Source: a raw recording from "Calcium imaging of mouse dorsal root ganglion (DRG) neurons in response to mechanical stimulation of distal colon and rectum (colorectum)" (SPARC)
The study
The authors record from ganglia (T12 to S1) still connected to the colorectum, kept ex vivo in Krebs solution at 32-34°C. They apply distension, fluid flow along the lining and chemicals to the colorectum, to characterize the chemosensitivity of its afferents and locate them among the ganglia.

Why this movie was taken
It is one of many routine recordings, not chosen for what it shows and possibly uneventful. It films the T12 ganglion of mouse 20200910 (saline group) during graded distension (steps from 15 to 60 mmHg, read from the file name). VGLUT2 sensory neurons express the calcium sensor GCaMP6f (brighter when calcium rises); only a small share serve the colon. Left: widefield fluorescence, reduced in size. Right: the same field aligned, showing each spot's rise over baseline relative to its surroundings (black none, white 5%), lightly smoothed. The right panel hides changes shared by the whole field; movement, focus shifts or debris can light it up, and rings or crescents are probably dust. 107 frames, one in 2 of 213 kept, so brief events can be missed. Stimulus times, frame interval and scale are not recorded; complete recordings of this series last about 30-35 s.

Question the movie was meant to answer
Do any neurons in this ganglion change their calcium signal during colorectal distension, and if so where and when?

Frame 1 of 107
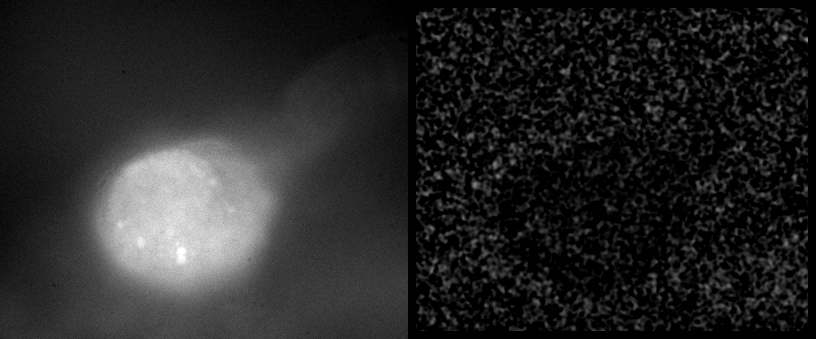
The T12 dorsal root ganglion packs sensory neuron cell bodies into a rounded mass, and a faint, tapering trunk leaving one side is probably its spinal nerve or dorsal root. Each neuron is pseudounipolar: one axon splits, with one branch running to peripheral tissue and the other to the spinal cord. The few neurons serving the colorectum reach it through the splanchnic nerves. Distension stretches their endings in the gut wall and opens mechanosensitive channels. If spikes follow and invade the soma, voltage-gated calcium channels open and GCaMP6f brightens within a fraction of a second, then returns to baseline over one to two seconds in such somata [PMC6513768]. Stepping from 15 to 60 mmHg probes both low-threshold afferents and those that need stronger, potentially noxious stretch.

At this moment no neuron stands out as active. The ganglion glows diffusely, as expected from resting GCaMP6f in many overlapping, out-of-focus somata. A handful of small bright spots, including a close pair near one margin, could be neurons with high resting calcium or strong expression, unhealthy cells, or autofluorescent material; one frame cannot separate these. The rise-over-baseline map holds only fine noise, weakest over the ganglion where more light makes the relative measurement steadier, so no soma-sized calcium rise is evident yet.

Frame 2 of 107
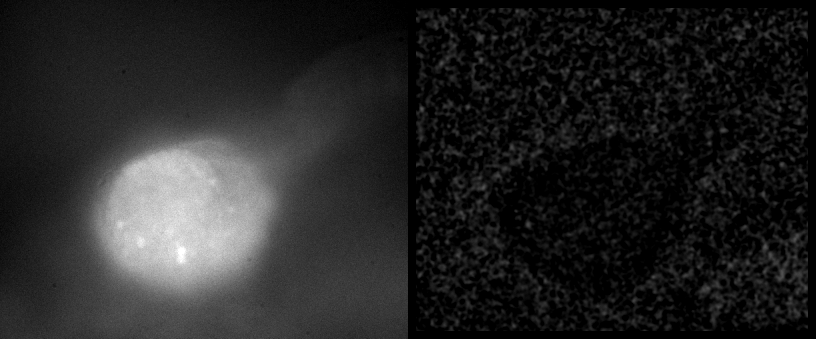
The neurons of this T12 ganglion stay at rest over this interval, with no convincing soma-sized calcium rise. One of the small bright spots near the ganglion's edge, away from the close pair, coincides with a very faint patch in the rise-over-baseline map. It is about as weak as the surrounding flicker and has appeared in only one frame. A neuron firing a few spikes could begin this way, but a bright spot shifting slightly in position or focus would leave the same trace. A real GCaMP6f transient should strengthen or persist and then decay over several frames.

The map's speckle weakens both over the ganglion and in the cell-free surroundings, so this is a recording effect and not neurons quieting. The silence says little yet about stretch sensitivity: the colorectum may not be distended at this point, and few T12 neurons are expected to serve it.

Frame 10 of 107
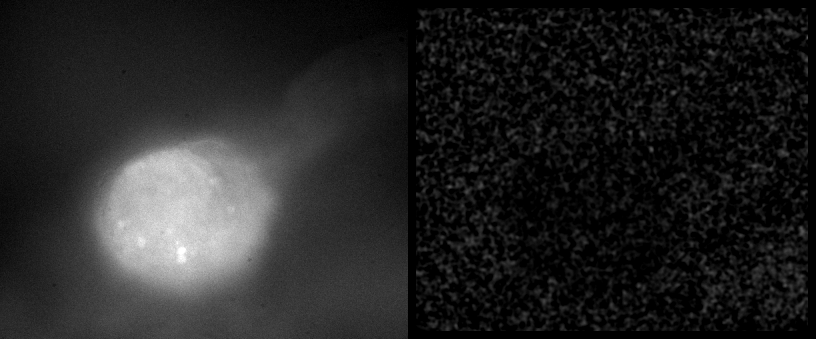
The T12 neurons remain quiet, but the ganglion itself moves: around frames 6-8 the bright spots shift together by a fraction of one percent of its width and then hold the new position, while dust in the same view stays put. Tissue moving against fixed dust is a real displacement, probably tension passed along the attached nerves. The first pressure step could pull this way, although bath flow or handling could too.

No soma shows a calcium rise that builds and then decays as a spike burst would make it. The faint patch over one bright spot near the ganglion's edge sinks into the flicker without strengthening, which weakens the idea that the neuron was starting to fire. The close pair and the other bright spots keep roughly their brightness, as stable strong expression, sustained high calcium or autofluorescence would; the pair's core is too bright in this view to reveal small changes.

If this is a complete recording of about 30-35 s, only 2-3 s have passed. If the shift does mark a first, gentle step, no in-focus neuron answers its onset.

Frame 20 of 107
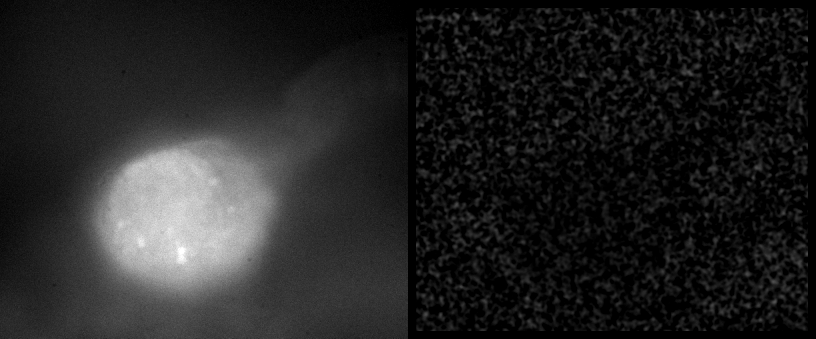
The T12 neurons stay quiet, and no soma develops a calcium rise that stands above the flicker and lasts across successive frames. The earlier candidate near the ganglion's edge has not reappeared, so it was probably noise or slight movement, not the start of firing.

The ganglion holds its shifted position until about frame 19, then starts back toward where it began. The displacement has lasted about 13 kept frames, roughly 4 s on the assumed timing. Earlier work with a similar preparation used pressure steps of 5 s each [PMC6513768], so a gentle step that pulled on the nerves and was then released would fit. The close pair's blurring at the end goes with this return and needs no calcium change.

About 6 s have probably passed. If a low-pressure step has just ended, no in-focus neuron here responded detectably. Low-threshold muscular afferents are relatively rare in the splanchnic supply [PMC6288476], so silence at low pressure would not be surprising. Deep or weakly firing neurons could still be masked by the ganglion's diffuse glow.

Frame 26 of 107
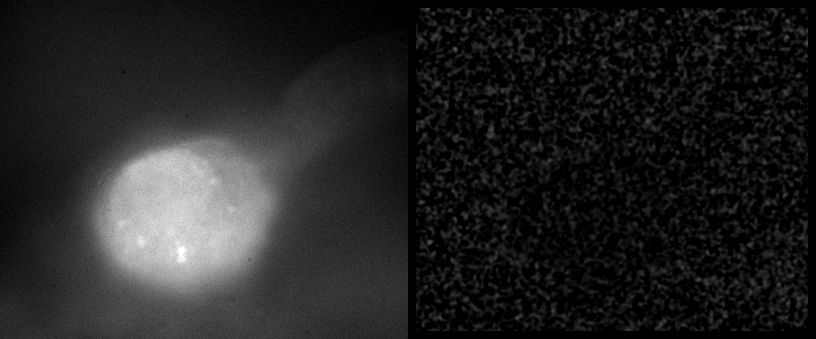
The T12 neurons remain at rest, and no soma shows a calcium rise that outlasts the frame-to-frame flicker. The map's strongest fluctuations lie in the cell-free area beside the ganglion, so they are measurement noise and not neuronal firing.

The ganglion rests at its starting position until about frame 24, then shifts again in the same direction as before, slightly farther. The close pair separates as it does so, without any matching rise in the map. A repeated, same-direction pull suggests a scheduled mechanical event, probably a second and stronger distension step tugging the nerves, more than random drift.

Roughly 8 s have probably passed. If that reading is right, neither the release of the first step nor the onset of the second drives a detectable response in this plane. A brief transient could still fall between the kept frames, although GCaMP6f usually decays slowly enough for a sizeable burst to leave a trace in the next one or two.

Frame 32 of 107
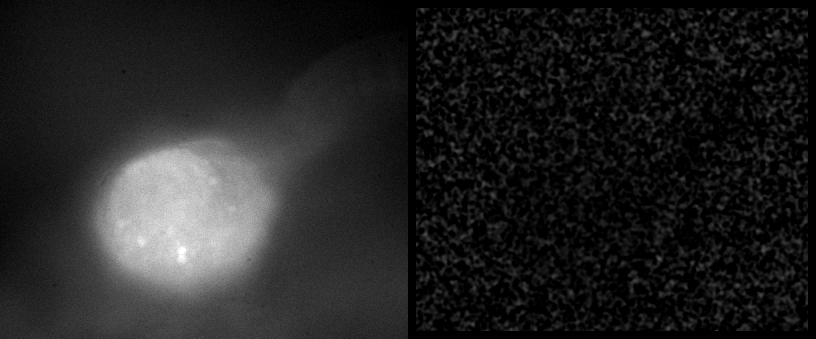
The T12 neurons stay at rest, and no soma shows a calcium rise that builds and then decays. Faint patches along the ganglion's margin come and go without strengthening, and they are no brighter than the flicker in the cell-free area. Slight movement of the ganglion's steep bright edge explains them at least as well as a weakly firing neuron.

The ganglion holds its second shifted position through these frames, and the close pair stays resolved without a matching rise in the map. Roughly 10 s have probably passed, about a third of a usual recording. A neuron firing steadily through a pressure step should hold its GCaMP6f signal up across several kept frames, so sustained, strong firing by any neuron in focus here is unlikely so far. If the held shift marks a second distension step, the afferents in this plane either serve other tissues or have thresholds not yet reached; without logged pressures that remains probable at best.

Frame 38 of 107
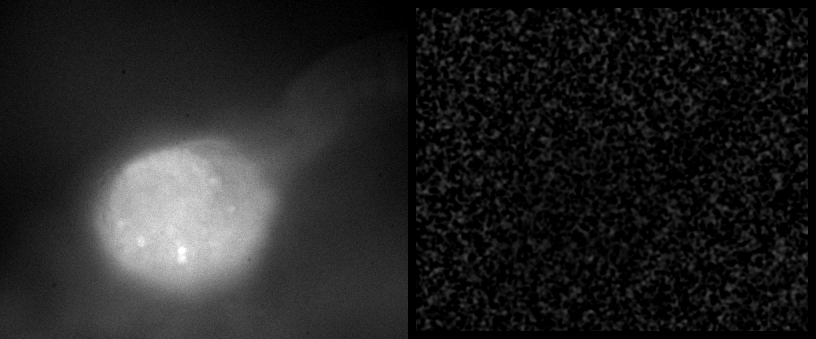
The T12 neurons stay at rest through this interval, and no soma shows a calcium rise that lasts from one kept frame to the next. Speckle in the rise-over-baseline map reshuffles every frame and remains weaker over the ganglion than in the cell-free surroundings, the opposite of what firing neurons would produce. The close pair and the other bright spots hold their brightness without a matching rise, so these cells or deposits are not being driven phasically.

Roughly 12 s have probably passed. The ganglion keeps its shifted position to the end, about 13-14 kept frames so far, which is again about the length of the first displacement. If this is a second step, continued silence fits a thoracolumbar ganglion: in other work, most mechanosensitive splanchnic colonic afferents are mesenteric or serosal fibres with thresholds in the noxious range, and low-threshold muscular fibres make up only about a tenth [PMC6288476]. Sparse spiking that lifts somatic calcium by only a percent or so could also stay hidden beneath the ganglion's out-of-focus glow.

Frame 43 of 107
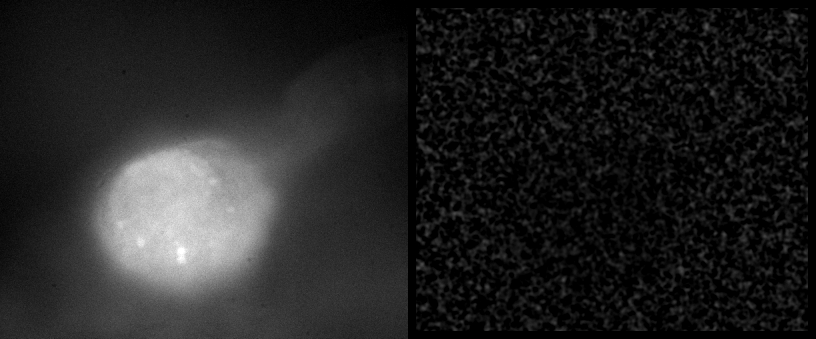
The T12 neurons remain at baseline, with no soma showing a calcium rise that persists between kept frames. One slightly stronger fleck in the map appears in a single frame, at or just outside the ganglion's edge, and is gone in the next. Calcium from a sizeable spike burst in a soma would normally clear more slowly than that, so this is noise.

The bright spots shift back together between frames 38 and 39, returning the ganglion to its original position, while dust in the view stays still. The ganglion itself moved, with no change in these cells' calcium. This is the second return after a displacement of about 13-14 kept frames, so a pull repeated on a schedule, probably distension steps acting through the attached nerves, fits better than bath flow.

About 12-14 s have probably passed. If a second step has just been released, it recruited no in-focus neuron detectably, and its release triggered none either.

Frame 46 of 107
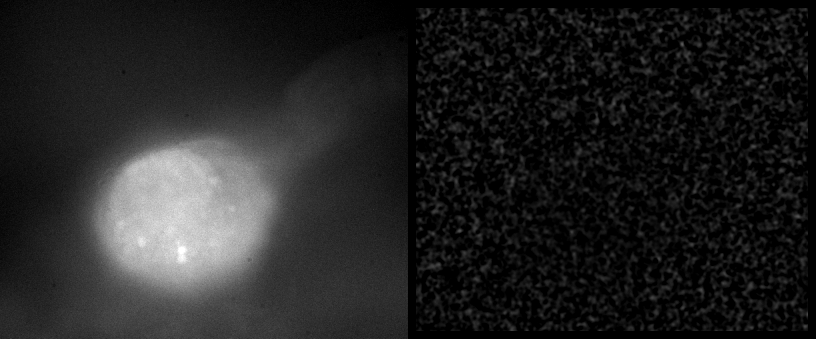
The T12 neurons stay at rest, and no soma within the ganglion shows a calcium rise that builds and decays. Two faint flecks in the map do last into a second frame, a streak just off the ganglion's margin and a small spot farther out, but both fade to the level of the flicker. Both seem to lie outside the mass of cell bodies, so drifting material, slight movement or chance noise explains them better than a firing neuron.

Around frames 44-45 the close pair and its neighbours shift together for the third time, in the same direction and a little farther than before, and keep their brightness. A third pull about 20 kept frames after the second, each slightly larger, is what graded distension steps would do if they tugged the ganglion by its nerves. Roughly 14-15 s have probably passed, nearly half of a usual recording. No in-focus neuron responds at the onset of this probable third step.

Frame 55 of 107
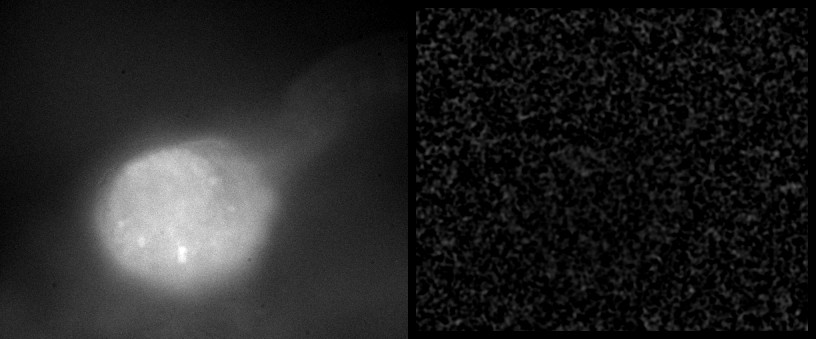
Just inside the ganglion's margin, across the mass from the close pair and away from the trunk's exit, the tissue shows the first weak rise to recur at one place. A diffuse patch emerges from the flicker at about frame 48, weakens a little, then strengthens slightly by the end. It averages well under one percent above baseline and is several times wider than the small bright spots, so it does not outline a single soma.

A deep, out-of-focus neuron, or a few neighbours firing weakly, could give such a blurred GCaMP6f signal. Movement is more likely: the ganglion is holding its third shifted position, its whole bright rim is slightly raised in the map at the same time, and another recording of this ganglion shows a similar patch on the same margin during the corresponding shift.

No in-focus soma clearly responds. About 16-18 s have probably passed; if the held shift marks a third pressure step, the in-focus neurons stay silent through most of it.

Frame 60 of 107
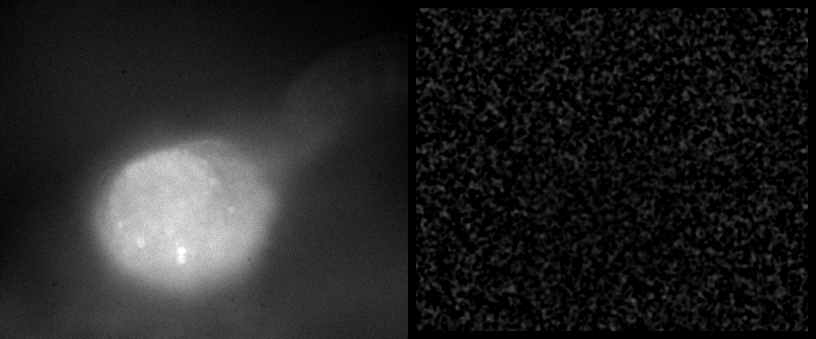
The weak, diffuse rise just inside the ganglion's margin fades away instead of growing into a clear response. It holds for about three kept frames at well under one percent above baseline, weakens, and is nearly lost in the flicker by the end, roughly 1-1.5 s in a recording of usual length. That decay would suit GCaMP6f dimming as a deep neuron, or a few neighbours, cleared calcium after a few spikes.

The ganglion, however, moves back to its original position at frames 57-58, and the glow along its rim falls at the same time. The patch lingers a frame or two after this return, which slightly weakens a pure movement explanation, but the map is smoothed in time and no soma outline ever appears.

No in-focus soma responds. At roughly 17-19 s, the third held displacement has ended after about 13 kept frames, close to the length of the first two. If these mark distension steps, the third also passed without a convincing response, and the patch stays a doubtful candidate.

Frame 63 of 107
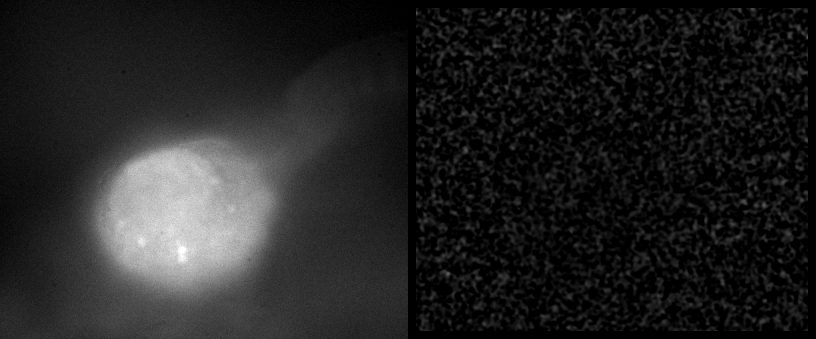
The T12 neurons stay mostly at rest as the ganglion is pulled a fourth time, farther than in any earlier shift, around frames 62-63. Graded steps, with the strongest last, would produce just this, so this is probably the onset of the highest pressure.

In the last frame a soma-sized area just inside the margin, between the close pair and a dark speck, brightens by about 1% in the raw signal. The other shifts produced nothing at this place, and dust beside it does not account for it, so a spike or a few in a slightly deep neuron could be starting. One frame this weak is barely visible in the map and could still be chance.

The diffuse patch inside the opposite margin does not return, so it was at most a brief, weak discharge, and movement remains the better explanation. The close pair looks a little less distinct, with no matching rise in the map, as the movement would explain. About 18-20 s have probably passed.

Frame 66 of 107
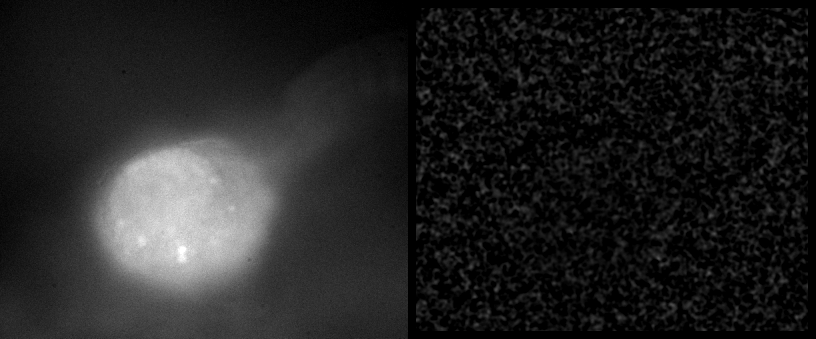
A neuron just inside the ganglion's margin, between the close pair and the dark speck, may have fired briefly at the start of the fourth displacement. Its small rise of about 1% falls to roughly 0.6% over the next two kept frames and is gone by frame 66. A fast rise followed by a fall over about a second suits GCaMP6f reporting one or a few spikes in a soma below focus. Elsewhere in the ganglion, the quiet frames before it hold no comparable blip lasting three frames, but it is too weak to be certain, and it coincides with the tissue shift.

The ganglion holds its strongest displacement so far. If this is the highest pressure step, a brief discharge at its onset would fit a high-threshold afferent that adapts quickly, as splanchnic mesenteric fibres often do [PMC6288476]. A sharp fleck at the speck itself is probably dust against moved tissue. The close pair shows no matching calcium signal, and the diffuse patch has not come back.

About 19-21 s have probably passed.

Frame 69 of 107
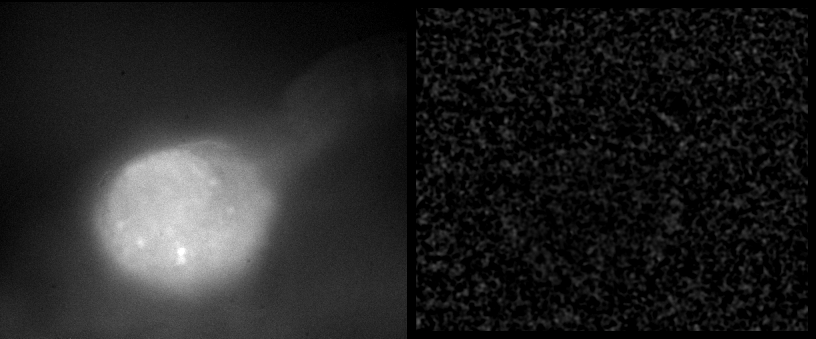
The T12 neurons stay at rest, and no soma develops a calcium rise that stands clear of the flicker. The site between the close pair and the dark speck is back at baseline, so its small earlier rise was not sustained firing. Along the ganglion's margin, just beyond where the trunk leaves, the map's speckle looks slightly denser in the last few frames. It stays as weak as the surrounding noise and outlines no cell, so it is not evidence of a firing neuron.

The ganglion holds its fourth, largest displacement. In the last frame the whole image jumps, dust included, so this is a jolt of the microscope or camera and not the tissue moving. The marginal speckle fits the bright edge lying off its usual position, and the short streak beside the trunk, present only in the last frame, is probably noise or the jolt.

About 20-22 s have probably passed. If the gut is now at its highest pressure, no in-focus neuron shows the sustained GCaMP6f rise expected from strong firing.

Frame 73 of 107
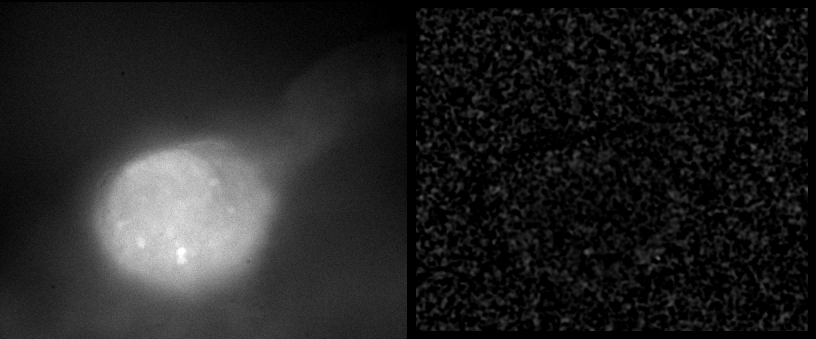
A neuron just inside the ganglion's margin, between the close pair and the dark speck, is probably beginning to raise its calcium. A faint soma-sized patch emerges there at about frames 71-72 and stays slightly less than 1% above baseline on average. It is weak, but it lies where the small brief rise appeared at the start of this displacement, which favours a cell. The ganglion still holds its fourth and largest shift, probably the highest pressure step, so recruitment of a high-threshold afferent would fit.

The whole image jolts in frames 71-73, dust included, so caution is needed. The jolt explains the thin dark band along the upper margin, the weak speckle inside it and the sharp fleck at the dark speck. It should not light a filled disc several cell-spot widths away from the speck. Another fleck coincides with the upper member of the close pair in these frames while the lower member looks less distinct; there, displacement remains the likelier cause.

About 21-24 s have probably passed.

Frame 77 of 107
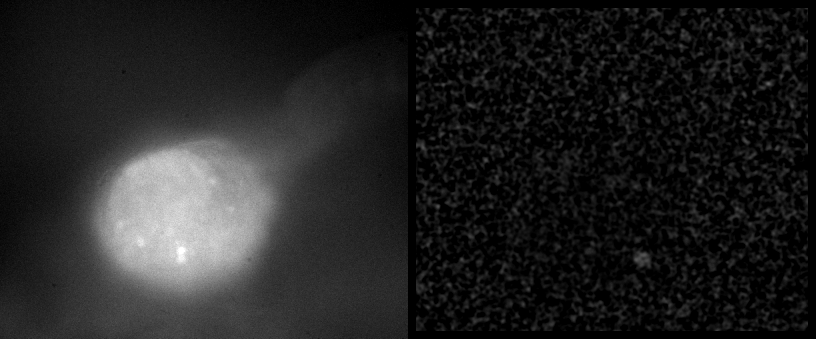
A neuron just inside the ganglion's margin, between the close pair and the dark speck, is probably firing: this is the recording's most convincing calcium rise so far. Its faint signal jumps to just over 2% above baseline between frames 74 and 75, within one kept frame, and stays there through frame 77 as a compact, soma-sized spot. A jump this fast suggests a burst or a quick rise in firing rate; the slower climb seen in the map comes partly from its smoothing in time. The small amplitude, with no obvious cell in the raw view, suggests a soma somewhat below focus and diluted by the ganglion's glow.

The flecks at the speck and at the pair's upper member fade while this patch holds, so dust and image jolts no longer explain it well. The ganglion returns to its original position at frame 76. If that marks release of the strongest pressure step, the neuron fired hardest at the step's very end and stayed active past it. At roughly 22-25 s, stretch could be driving this cell, but spontaneous firing remains possible.

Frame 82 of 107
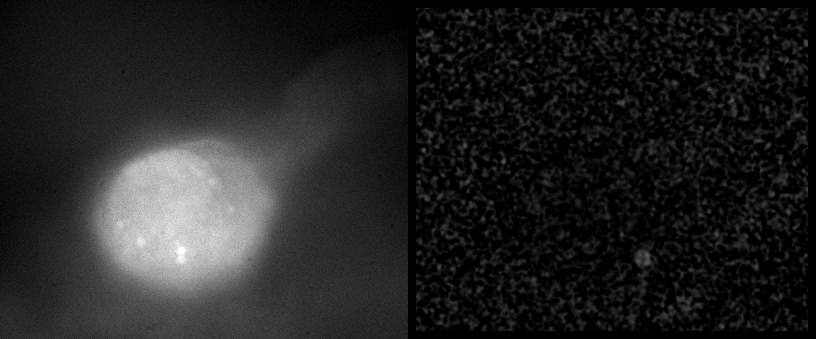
The neuron just inside the ganglion's margin, between the close pair and the dark speck, is probably still firing. Its calcium rise stays in the same place through every kept frame, settles near 1.5%, and ends slightly higher as a rounder, better-defined, soma-sized disc. A single burst should have dimmed noticeably over these roughly 1.5 s, so the plateau suggests spikes keep reloading the soma with calcium about as fast as it is cleared.

The ganglion has been back in its original position since frame 76. If that return marks release of the pressure, this activity is not simple firing to held stretch. It could be an after-discharge following strong distension, a response to gut contraction or recoil, or a spontaneous train that happened to start then.

The ganglion is nearly still and the dust fixed while the disc holds, and the close pair and other bright spots show no comparable rise, so movement is an unlikely cause. A faint patch in the last frame lies outside the ganglion and is probably noise. No second neuron has joined by about 23-27 s, so any recruitment is sparse.

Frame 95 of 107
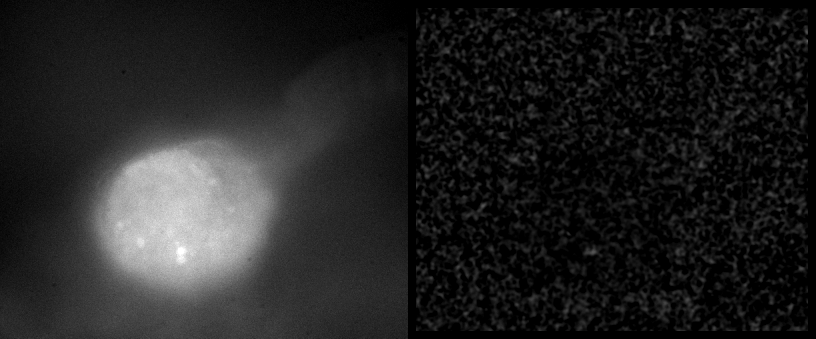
The neuron near the dark speck has probably stopped firing, or dropped to a rate its soma can clear. Its calcium signal weakens from frame 83, is lost in the flicker by frame 86 and does not return. A fall over roughly a second suits GCaMP6f dimming once spikes stop reloading the cell. The strong phase lasted about 3 s, after a faint lead-in of about a second. The ganglion does not move as the signal disappears, so dust or displacement cannot easily account for its reversal; this strengthens the neuronal reading. If pressure was released when the ganglion returned to its original position, firing outlasted it by about 3 s before ending.

No other neuron takes over. A small fleck at the close pair's upper member grows over the last few frames, while the lower member looks less distinct; this resembles the earlier focus or movement effect. A faint patch beside the trunk lies outside the cell bodies and fades. About 27-31 s have probably passed.

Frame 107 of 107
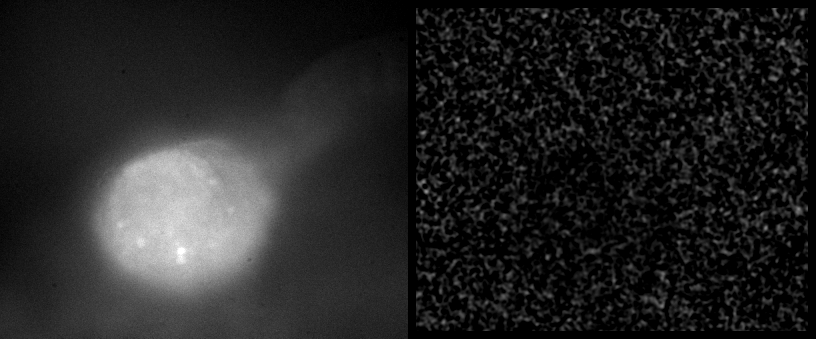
The T12 neurons finish the recording without another convincing response, and the neuron near the dark speck does not fire detectably again. The fleck at the close pair's upper member stays in one place at a percent or so above baseline through most of this interval, then is hard to separate when the last frame's noise rises everywhere. A cell with slightly raised calcium could do this. However, the fleck is a small, slanted sliver, not a filled soma, and the image softens slightly toward the end, so a lasting focus or position shift is likelier. Faint streaks along the trunk also suggest slow drift.

The ganglion keeps to its resting position throughout, so probably no further pressure step is applied. Over the recording, this ganglion shows at most one probable responder, active late and strongly for about 3 s, plus one doubtful diffuse rise near the middle. Sparse colorectal innervation at T12 would fit that. The responder began during the fourth and largest displacement, which favours a link with strong distension, but without logged pressures the link stays probable at best, and weak or deep responders may have been missed.

